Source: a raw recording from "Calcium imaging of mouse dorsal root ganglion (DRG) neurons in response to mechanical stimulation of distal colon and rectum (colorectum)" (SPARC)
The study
The authors record dorsal root ganglion (DRG) neurons of mice while stimulating the attached distal colon and rectum mechanically (distension, mucosal shear) and chemically, to characterise colorectal afferents and map where they lie in thoracolumbar and lumbosacral ganglia.

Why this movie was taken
It is one of many routine recordings and was not chosen for what it shows. It films the L5 DRG of a female mouse (18.2 weeks, saline group), ex vivo and still connected to the colorectum. VGLUT2 sensory neurons express GCaMP6f (brighter when calcium rises); widefield. The file name suggests graded distension, probably steps from 15 to 60 mmHg; onset times are not recorded. Only a small share of a ganglion's neurons serve the colon. Top: fluorescence as deposited, reduced in size. Bottom: same field, aligned, each spot's rise over its baseline relative to its surroundings (black none, white 4%), lightly smoothed in space and time; it hides field-wide changes, and focus shifts, movement or debris can light it up. Rings or crescents there when tissue shifts are probably dust on the optics. 175 frames, one in 12 of 2100, over about 35 s (timed from this mouse's other recordings), so brief events can be missed. Scale not recorded.

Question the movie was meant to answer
Do any neurons in this ganglion change their calcium signal during the recording, and if so, where and when?

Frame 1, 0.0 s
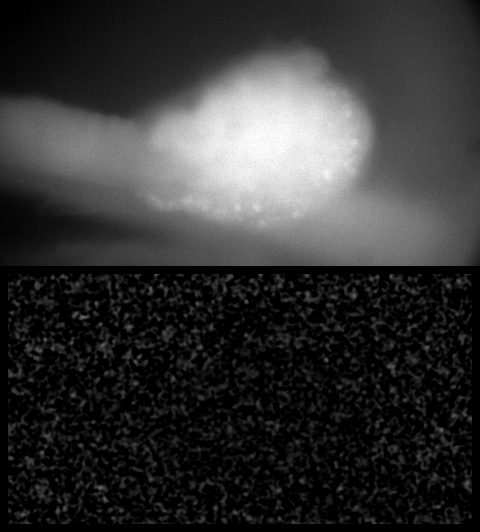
No L5 neuron stands out above its baseline in this frame: the relative-change map holds only fine, scattered noise that does not follow the ganglion's outline. The ganglion is a swelling packed with sensory cell bodies, continuous with a paler fibre bundle on one side, either spinal nerve or dorsal root. Individual GCaMP6f-expressing somata resolve as bright dots along its lower and far margins, where the plane of focus cuts the tissue; the thick centre and nerve end lie out of focus, so their many cells merge into a glow. That brightness reflects indicator level, cell density and resting calcium, so a bright soma is not necessarily a firing one.

Each of these neurons is pseudounipolar, with one axon branch to the periphery and one to the spinal cord. In colorectal afferents generally, stretch of the gut wall opens mechanosensitive channels at the endings; spikes travel to the ganglion and invade the soma, where voltage-gated channels admit calcium. GCaMP6f should report this as a fast rise and a decay over 1–2 s, as measured in this kind of preparation (PMC6513768).

Distension therefore asks which somata here are wired to the colon. In an earlier survey only 7 of 791 lumbosacral colorectal afferents lay in L5 (PMC6513768), so responses here may be sparse or absent.

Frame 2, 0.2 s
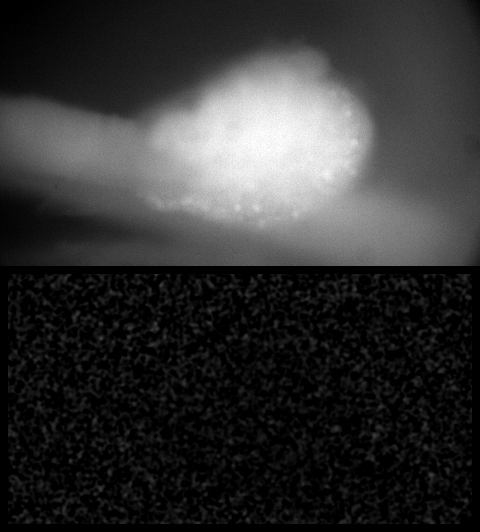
Almost all L5 neurons stay quiet over these 0.2 s, but one place may be starting to brighten. Just inside the lower part of the far margin, the relative-change map is faintly lifted, by about 0.5%, which is close enough to the noise that a firing cell there is only a possibility. Elsewhere the map still holds only scattered grain that covers ganglion, nerve and empty background alike. That grain is fainter than before, probably because the smoothing has more frames to average, so it does not mean calcium has fallen.

A soma invaded by even a short burst of spikes would probably still be carrying calcium now, because GCaMP6f signals in DRG cell bodies take 1–2 s to return to baseline (PMC6513768). The silence of the other somata therefore suggests little strong firing among the neurons that can be resolved. It cannot exclude single spikes, cells buried in the central glow, or a rise shared across the whole ganglion. It also cannot tell an unstretched colon from a stretched one with no responding afferents here.

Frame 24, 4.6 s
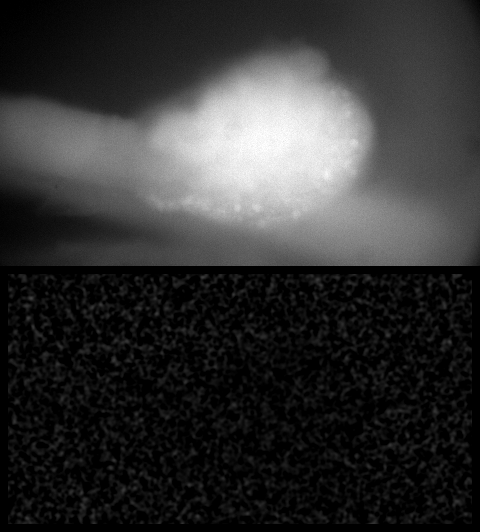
One L5 neuron probably fired over most of this interval, while the rest of the ganglion stayed quiet. Its spot lies just inside the lower part of the far margin, a little inward of the brightest somata. The relative-change map is already faintly lifted there by 0.2 s, peaks at about 1% near 1.4–1.6 s, stays at about 0.6% until 3.0 s and is back at baseline by 4.0 s. The same rise appears in the fluorescence itself. Its soma-like size and fixed position fit calcium entering one cell body and then being pumped out or buffered.

The rise is small, but about four times the largest later fluctuation at that spot, and the tissue moves hardly at all in these seconds, so a shift is an unlikely cause. GCaMP6f in these somata returns to baseline 1–2 s after one spike (PMC6513768), so over three seconds of raised calcium suggests repeated firing at a low rate. Glow from neighbouring and deeper cells would dilute the true response. Because the rise began with, or before, the recording, spontaneous activity, a stimulus and the switching-on of the light cannot be told apart. By 4.6 s, no soma stands out.

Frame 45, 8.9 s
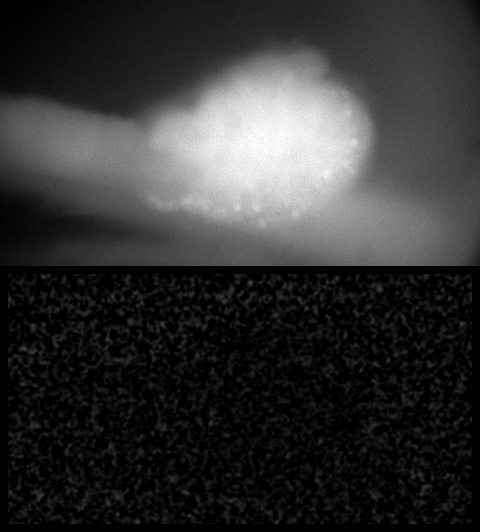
The resolvable L5 neurons stayed quiet from 4.6 to 8.9 s. No soma along the lower or far margin rises above its baseline and holds there, and the relative-change map carries only grain that reshuffles from frame to frame, no stronger over the ganglion than over the nerve or the empty background.

The neuron that probably fired in the first seconds does not brighten again. Its discharge therefore ended by about 4 s, which argues against ongoing rhythmic firing in that cell but does not say what started it.

Slowly adapting colorectal afferents generally keep firing while the gut wall is held stretched, which should keep soma calcium raised for seconds. None of the visible somata does this here, so probably either the colon is not distended now or these cells serve other targets.

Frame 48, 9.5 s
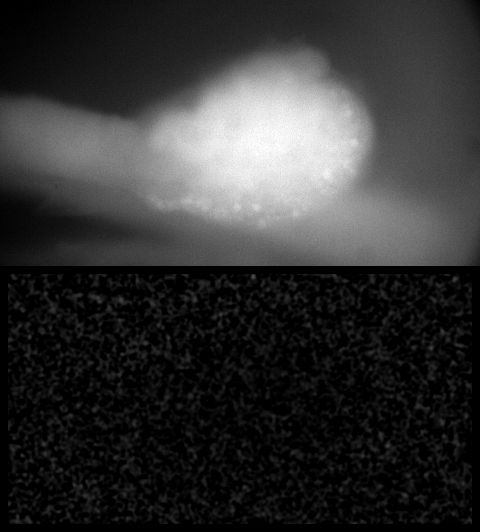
The resolvable L5 neurons remain quiet from 8.9 to 9.5 s. No soma along the lower or far margin rises above its baseline and holds, and the neuron suspected of firing near 1.6 s stays silent. The relative-change map shows only grain that rearranges between frames, including over the nerve and the empty background where there are no cell bodies to respond.

The grain is, if anything, finer over the bright centre of the ganglion, as photon noise would be where more light is collected. That does not make the centre a better place to detect firing, because glow from overlapping neurons dilutes any one cell's calcium rise. So the silence is most informative for the marginal somata: over this half-second they show no sign of the strong or sustained firing that distension would be expected to drive in a colorectal afferent.

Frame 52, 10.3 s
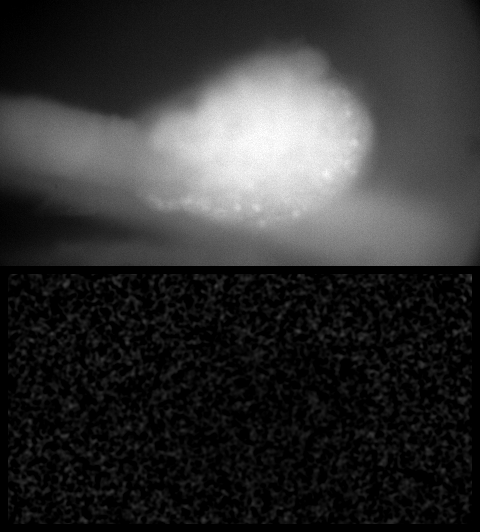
The resolvable L5 neurons show no calcium response between 9.5 and 10.3 s. No soma along the lower or far margin brightens and holds from frame to frame, and the neuron suspected of firing near 1.6 s remains at baseline. The strongest flicker in the relative-change map lies toward the nerve and the dim background rather than over cell bodies, which points to noise and not to firing.

The ganglion and its marginal somata also keep their positions and sharpness, so movement or defocus is unlikely to be hiding a response in these cells. It also gives no sign of a tug passed along the nerve from a moving colon, although a gentle distension might not move the ganglion at all. The quiet therefore still fits either an unstretched gut or visible neurons that serve other targets.

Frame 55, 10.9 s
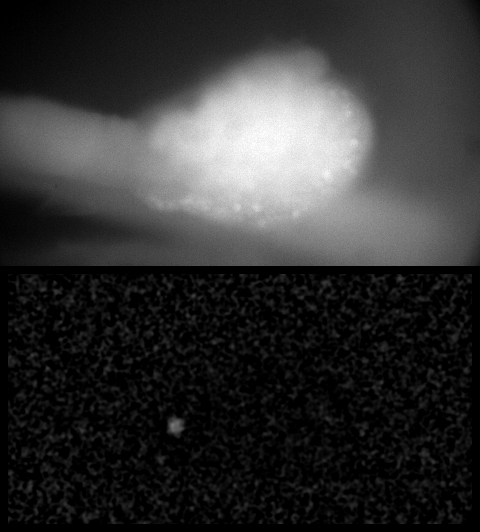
A neuron in L5 is now raising its calcium, the clearest response so far. It lies at the ganglion's nerve end, where the bright swelling gives way to the paler nerve, about midway between the upper and lower borders and several soma widths from the row of somata along the lower margin; it is not where the early rise occurred. The relative-change map is at baseline there at 10.3 s, barely lifted at 10.5 s, distinct at 10.7 s and brighter at 10.9 s, when the fluorescence over the cell is about 2.5% above baseline. A compact rise that holds its place fits spikes invading one cell body and opening voltage-gated calcium channels.

No discrete soma stands out there in the raw fluorescence, and the responding spot is about 1.5 to 2 times as wide as the sharp marginal somata, so the cell is probably out of focus. Another recording of this ganglion, focused at a different level, does show a small sharp soma at this place that fires strongly. Blur and overlying glow would make its true rise larger than measured here. The ganglion does not visibly shift, which argues against movement. Distension could be driving it, but so could spontaneous firing; whether calcium stays raised will help. Its neighbours stay essentially quiet.

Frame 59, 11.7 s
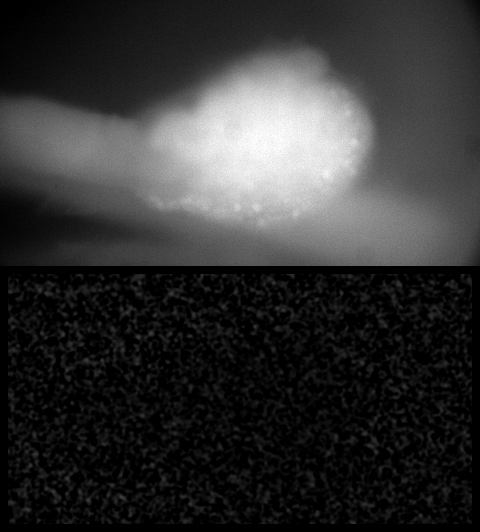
The active L5 neuron has stopped firing, or nearly so, and its calcium has returned close to baseline. The relative-change map peaks over this cell at about 10.9 s, is slightly weaker at 11.1 s, clearly dimmer at 11.3 s, barely there at 11.5 s and lost in the grain by 11.7 s. The signal took roughly 0.4 s to rise and 0.6–0.8 s to fall, without moving. That asymmetry is what GCaMP6f gives when a short burst, perhaps only one or a few spikes, lets calcium in and pumps and buffers then remove it; in these somata one spike typically adds more than 3% and clears within 1–2 s (PMC6513768). Drifting debris would be expected to change position.

A slowly adapting afferent under held stretch should have stayed raised, so spontaneous firing or a rapidly adapting response to a change in stretch fits better. No other soma clearly joined in, which gives no support to recruitment of several afferents.

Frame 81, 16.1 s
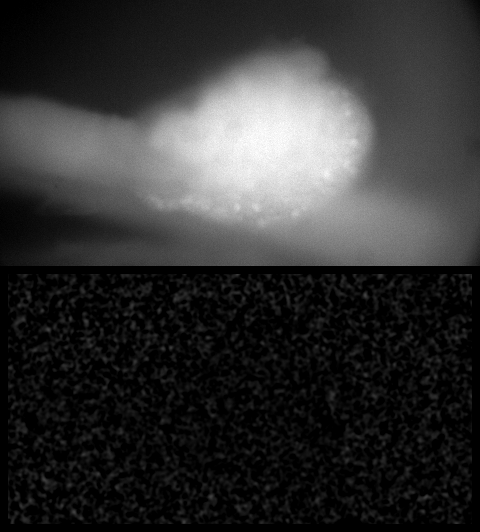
The resolvable L5 neurons show no clear calcium rise from 11.7 to 16.1 s. The neuron that fired near 10.9 s stays at baseline, the earlier suspect stays silent, and the relative-change map holds only grain that rearranges from frame to frame. At 16.1 s a faint, narrow streak lies just inside the far margin, but it is little stronger than the grain and not soma-shaped, so slight tissue movement is as likely as a cell starting to fire.

The 10.9 s event therefore stands as an isolated burst: a similar one, lasting about a second, should have shown in at least one of the frames viewed here. More than four seconds without a repeat argues against frequent bursting in that cell. It fits occasional spontaneous firing, or a rapidly adapting afferent that signalled one change in stretch and then fell silent, and without an onset time the two cannot be separated. No neuron shows the sustained calcium expected of a slowly adapting afferent under held distension.

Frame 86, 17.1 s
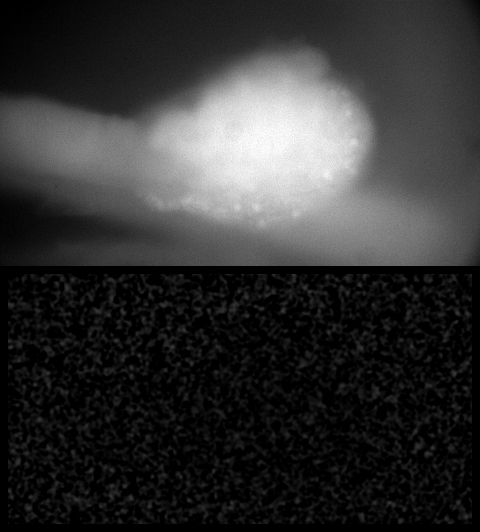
The resolvable L5 neurons stay at calcium baseline from 16.1 to 17.1 s. No soma along the lower or far margin brightens and holds, and neither the neuron that fired near 10.9 s nor the earlier suspect becomes active again. The relative-change map carries only grain that rearranges between frames, with its strongest flicker over the nerve and dim background, where there are few or no cell bodies to respond.

The faint streak just inside the far margin at 16.1 s is lost by 16.3 s. A neuron beginning to fire should have brightened further or faded over several tenths of a second, as the 10.9 s cell did, so the streak was probably noise or a slight tissue shift. The marginal somata keep their positions and sharpness, so this silence is probably real for them: still no sign of an afferent under sustained drive, though weak firing in buried cells could go unseen.

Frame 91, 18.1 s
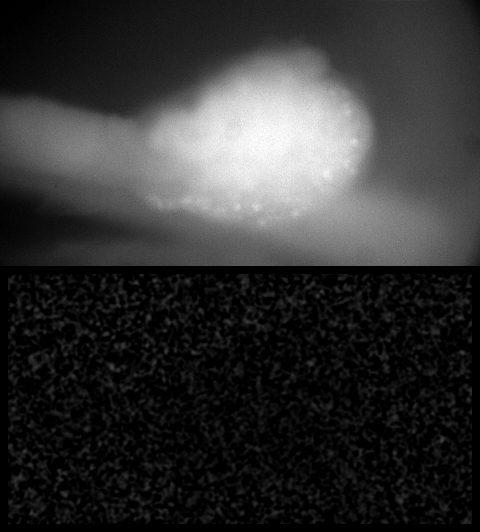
The resolvable L5 neurons stay at calcium baseline from 17.1 to 18.1 s. No soma along the lower or far margin brightens and holds, and neither the neuron that fired near 10.9 s nor the earlier suspect becomes active again. That cell has now gone about seven seconds without a visible second burst, which weakens any idea of regular discharge.

At 18.1 s the relative-change map shows a faint ring over the edge of the nerve, well away from the cell bodies. Axons there would not be expected to give a ring of calcium signal, and dust seen against slightly shifting tissue would, so I do not read it as activity. The marginal somata seem displaced by a hair at most, so the tissue may be just beginning to move. A tug from the distending colon could do that, but so could drift in the bath; if movement grows, new bright spots will need more caution.

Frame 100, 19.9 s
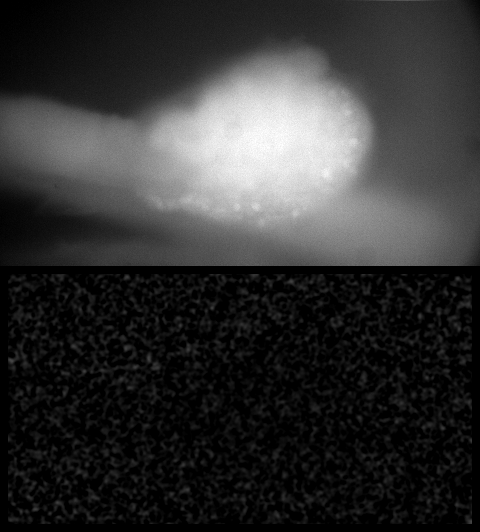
The resolvable L5 neurons stay at calcium baseline from 18.1 to 19.9 s. No soma along the lower or far margin brightens and holds, and the neuron that fired near 10.9 s shows no second burst about nine seconds on, so its discharge still looks isolated.

The faint ring over the nerve is lost by 18.5 s. At 19.7 and 19.9 s, a weak, thin line of flicker appears in the relative-change map along the nerve's upper border, close to where it joins the ganglion. It is barely above the grain and follows a tissue edge, with no soma-like shape, so a slight shift of the nerve is likelier than calcium entering axons. Some marginal somata also look very slightly displaced and softer, which fits small movement. That could be a pull from the colon or drift in the bath, and by itself does not show that distension has begun. Any weak firing during this shift would be harder to recognise.

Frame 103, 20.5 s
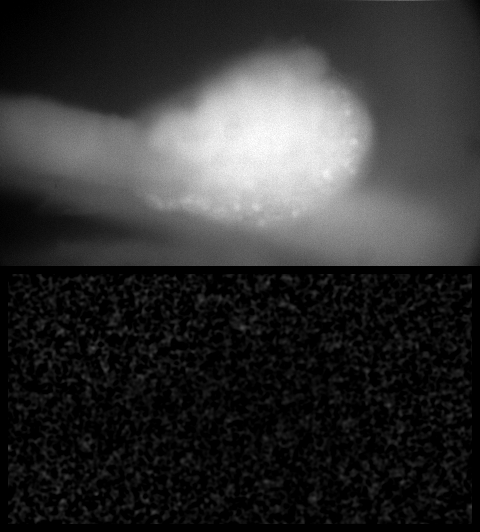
The resolvable L5 neurons stay at calcium baseline from 19.9 to 20.5 s. No soma along the lower or far margin brightens and holds, and the neuron that fired near 10.9 s remains silent. The weak line along the nerve's upper border does not persist as a distinct feature, which supports reading it as slight movement or noise and not as calcium entering axons.

The relative-change map shows a faint small patch at the ganglion's upper edge, hazy since about 19.7 s and most distinct at 20.5 s, at about 0.7%. It has lasted most of a second, so it is more than one frame's noise, but a firing cell there is no more than a guess. The tissue has been slightly displaced since about 18 s, and a steep brightness edge like this one is where such a shift would easily mimic a calcium rise.

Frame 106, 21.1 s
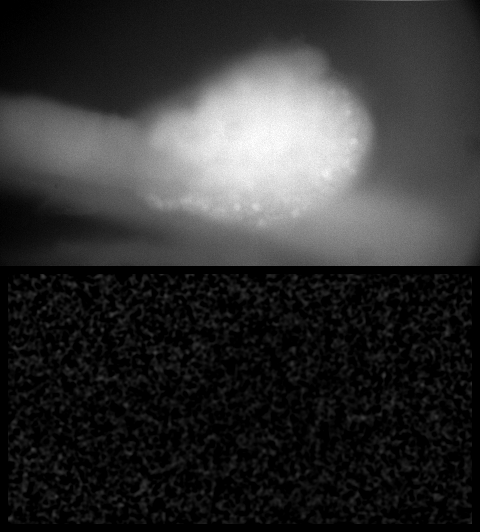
The resolvable L5 neurons stay at calcium baseline from 20.5 to 21.1 s. The faint patch at the ganglion's upper edge is weaker at 20.7 s and gone from the relative-change map by 20.9 s. It lasted about a second in all, which is possible for a calcium transient, but it was weak, hazy and on a steep tissue edge that had shifted slightly, so I do not count it as a firing cell.

The neuron that fired near 10.9 s has now gone about ten seconds without a visible repeat. At 21.1 s a weak, short streak lies near the far-margin somata, but it is no stronger than the grain elsewhere and appears in one frame only, so I do not count it as activity. The marginal somata hold their places to within a hair, so any movement remains small. None shows the sustained calcium expected of a slowly adapting afferent under held stretch.

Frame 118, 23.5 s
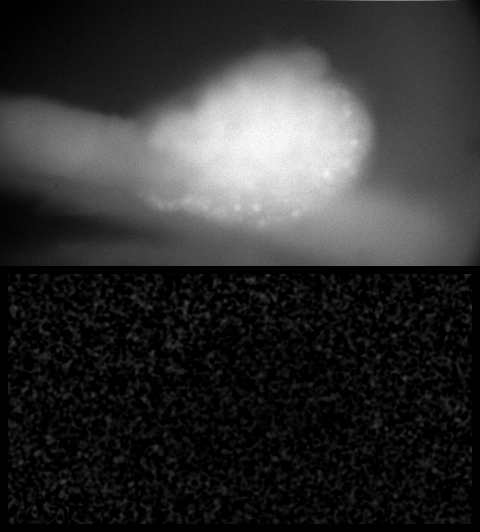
The resolvable L5 neurons stay at calcium baseline from 21.1 to 23.5 s. No soma along the lower or far margin brightens and holds, and the streak near the far-margin somata is gone by 21.5 s, so it was probably noise. The neuron that fired near 10.9 s has gone more than twelve seconds without a visible repeat, which leaves its burst a single event and still cannot separate a spontaneous discharge from a rapidly adapting response.

A very weak band of flicker follows the nerve's upper border again around 22.3 s and is lost by 22.7 s. Its return at the same tissue edge favours slight movement over calcium entering axons. Some far-margin somata look a touch crisper at 23.5 s without any rise in the relative-change map, which fits a small focus change and not firing. If the colon is being held distended now, none of these visible cells shows the sustained drive expected of a slowly adapting afferent.

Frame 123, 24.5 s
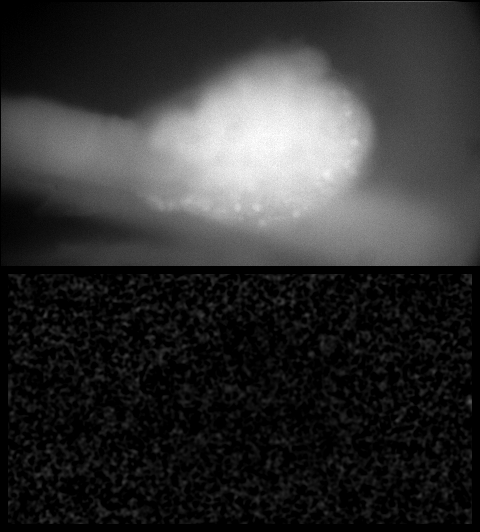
The resolvable L5 neurons stay at calcium baseline from 23.5 to 24.5 s. No soma along the lower or far margin brightens and holds, and the neuron that fired near 10.9 s has now gone more than thirteen seconds without a visible repeat.

At 24.5 s the relative-change map shows a faint, roughly ring-shaped patch at the ganglion's upper far edge, beside the notch, hardly above the grain and not recognisable at 24.3 s. A starting calcium rise is possible, but the tissue has probably just shifted slightly: some lower-margin somata are displaced by a hair, and a small spot lights up in the map at the field's far edge, beyond the ganglion, where no neuron lies and dust is likely. A steep tissue edge or dust could therefore make the patch too. A firing neuron should brighten or fade smoothly in place over the next several tenths of a second.

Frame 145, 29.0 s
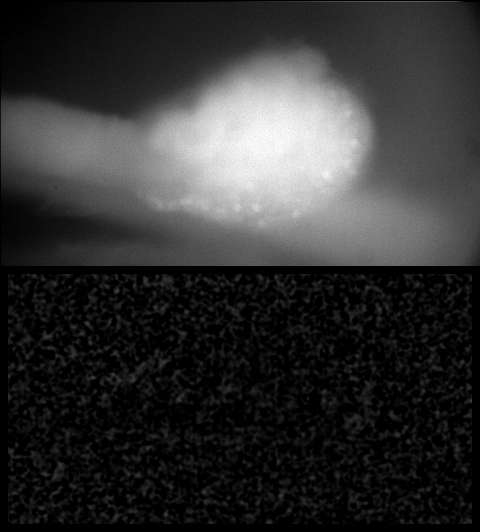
The resolvable L5 neurons show no convincing calcium rise from 24.5 to 29.0 s. The faint patch beside the notch is gone by 25.3 s and does not return, so it was probably a tissue shift or noise, although a weak, short event cannot be excluded. The neuron that fired near 10.9 s has gone about eighteen seconds without a visible repeat.

The relative-change map flickers weakly beside a bright far-margin soma at 25.3 s, and again nearby at 29.0 s, without a clear rise and decay. By 29.0 s several marginal somata look crisper and one just inside the lower margin is easier to see, so a small focus change could produce this flicker without any spikes. The thin oblique streak at the upper edge where nerve meets ganglion follows a tissue border, which also points to movement. None of these cells shows the held calcium expected of a slowly adapting afferent under stretch.

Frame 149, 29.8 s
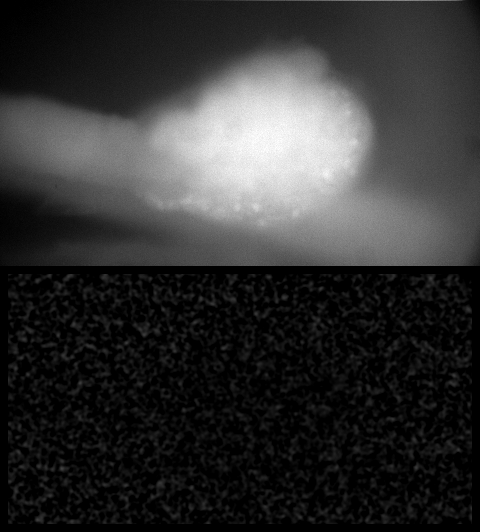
The resolvable L5 neurons stay at calcium baseline from 29.0 to 29.8 s. The flicker beside the far-margin somata is still weakly present at 29.2 s but is lost by 29.6 s without growing into a compact spot. The streak where nerve meets ganglion fades over the same few tenths of a second. Meanwhile the soma just inside the lower margin, easier to see at 29.0 s, becomes indistinct again. Separate places settling together fits the tissue moving slightly and returning better than spikes in particular cells.

A faint patch in the relative-change map at 29.6 and 29.8 s lies over dark background above the nerve–ganglion junction, where no cell bodies are seen, so it is probably noise or something drifting in the bath. The neuron that fired near 10.9 s has gone almost nineteen seconds without a visible repeat, and no soma shows the held calcium expected of a slowly adapting afferent under sustained stretch.

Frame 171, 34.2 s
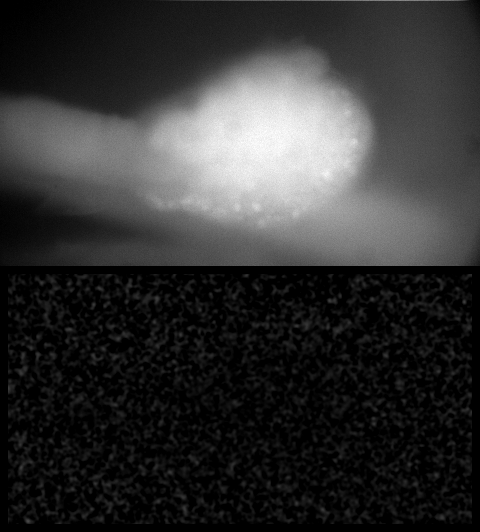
The resolvable L5 neurons stay at calcium baseline from 29.8 to 34.2 s, close to the end of the recording. No soma along the lower or far margin brightens and holds. The faint patch over dark background above the nerve–ganglion junction is gone by 30.6 s, which supports reading it as noise or debris. The marginal somata keep their positions, so movement is unlikely to be hiding a strong response in them.

The neuron that fired near 10.9 s has gone about 23 seconds without a visible repeat. Its burst is the clearest calcium transient so far, and the weaker, longer rise near the far margin in the first 4 s is probably a second. Neither can be assigned to the colon without a distension time: one brief burst fits spontaneous firing or a rapidly adapting afferent, and the early rise was already under way as the recording began. The absence of held calcium since then fits the few colorectal afferents expected in L5. Weak firing and buried cells could have been missed, but a large ganglion-wide rise is unlikely, because the raw fluorescence only drifts down by about 1.5% over the recording.

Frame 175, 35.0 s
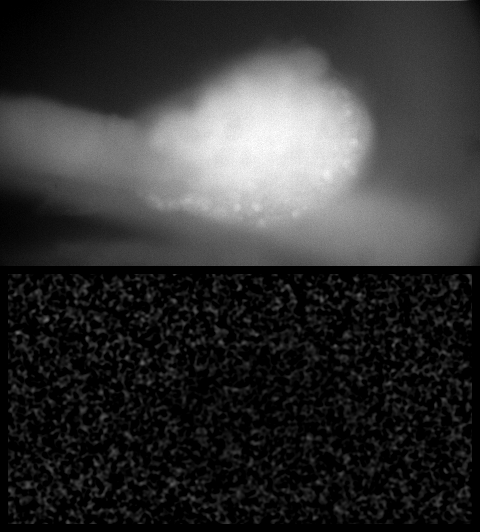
The resolvable L5 neurons end the recording at calcium baseline, with no soma along the lower or far margin brightening and holding from 34.2 to 35.0 s. The relative-change map grows grainier at 35.0 s, but equally over nerve and empty background, probably because the smoothing has fewer frames to average at the movie's end, so it is not a late burst of firing. The neuron that fired near 10.9 s stays silent, about 24 seconds on.

So the movie's answer is two responders: one clear, at the ganglion's nerve end midway between its upper and lower borders, whose calcium rose and cleared within about 1.2 s; and one weaker but probable, just inside the lower far margin, raised from the first frames until about 3.6 s. After that no visible cell shows the sustained calcium that a slowly adapting colorectal afferent would be expected to hold under stretch. Whether either discharge came from the colon or arose spontaneously would need the pressure record and repeated distensions.

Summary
Colorectal afferents turn gut stretch into spikes. These can invade the soma in the ganglion, where voltage-gated channels admit calcium and GCaMP6f brightens. In this L5 ganglion almost every resolvable neuron stayed at calcium baseline for 35 s.

One neuron, at the ganglion's nerve end about midway between the upper and lower borders, raised its calcium from about 10.5 s. It peaked near 10.9 s at about 2.5% and was back near baseline by 11.7 s. The rise was faster than the fall, as expected when a short burst lets calcium in and pumps and buffers then clear it. No neighbour clearly joined in, and no repeat was visible in the next 24 s.

A second, weaker neuron just inside the lower far margin was probably active at the start: raised by 0.2 s, about 1% near 1.4–1.6 s, and at baseline by 4.0 s. That is longer than one spike's signal, so it probably fired repeatedly. Later flicker, mostly along tissue edges from 18 to 30 s, fits slight movement or noise better than firing. No cell held raised calcium after 4 s.

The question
Largely answered for where and when. The nerve-end neuron clearly changed its calcium; the frames from 10.5 to 11.5 s show it, with 10.3 and 11.7 s as the quiet frames on either side. The far-margin neuron is a probable second responder, in the frames from 0.2 to 3.6 s. Both places also brightened in another recording of this ganglion at the same focus, under mucosal flow, weakly and in its first few seconds, which supports their being real cells.

The movie does not show whether the colon drove either discharge, because distension times are missing. Single spikes in out-of-focus or buried cells could have escaped detection. Transients lasting about a second could hardly fall between frames 0.2 s apart, and a large ganglion-wide rise is unlikely, since the raw fluorescence only drifts down by about 1.5%.

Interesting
1. The 10.9 s neuron fired one short burst here, but it is not a rarely active cell. In two other recordings of this ganglion, focused at another level, a soma at the same place fires in long, irregularly spaced bouts, under probable distension in one and mucosal flow in the other. It could be a colorectal afferent, but the seven L5 colorectal afferents reported earlier answered only noxious distension (PMC6513768), and irregular bouts also fit spontaneous bursting. I am sure of the transient, not of its cause. Repeated distensions with a synchronised pressure trace, plus retrograde labelling from the colon, would separate these.

2. That neuron did not stand out at rest because it is out of focus here. In the recordings where it is sharp, the ganglion's centre and nerve end are sharp too and the margins blur, so it probably lies nearer the objective than the marginal somata; which way the focus moved is my guess. Its true rise must be larger than 2.5%. A focal series or two-photon imaging would give its depth and amplitude.

3. The bright marginal somata showed no convincing firing. Spontaneous activity is rare in healthy sensory neurons (PMC11017743), but damaged axons or weak indicator responses could also make them silent; confidence is moderate at best. Electrical stimulation of the nerve, then high potassium, would test conduction and indicator response.

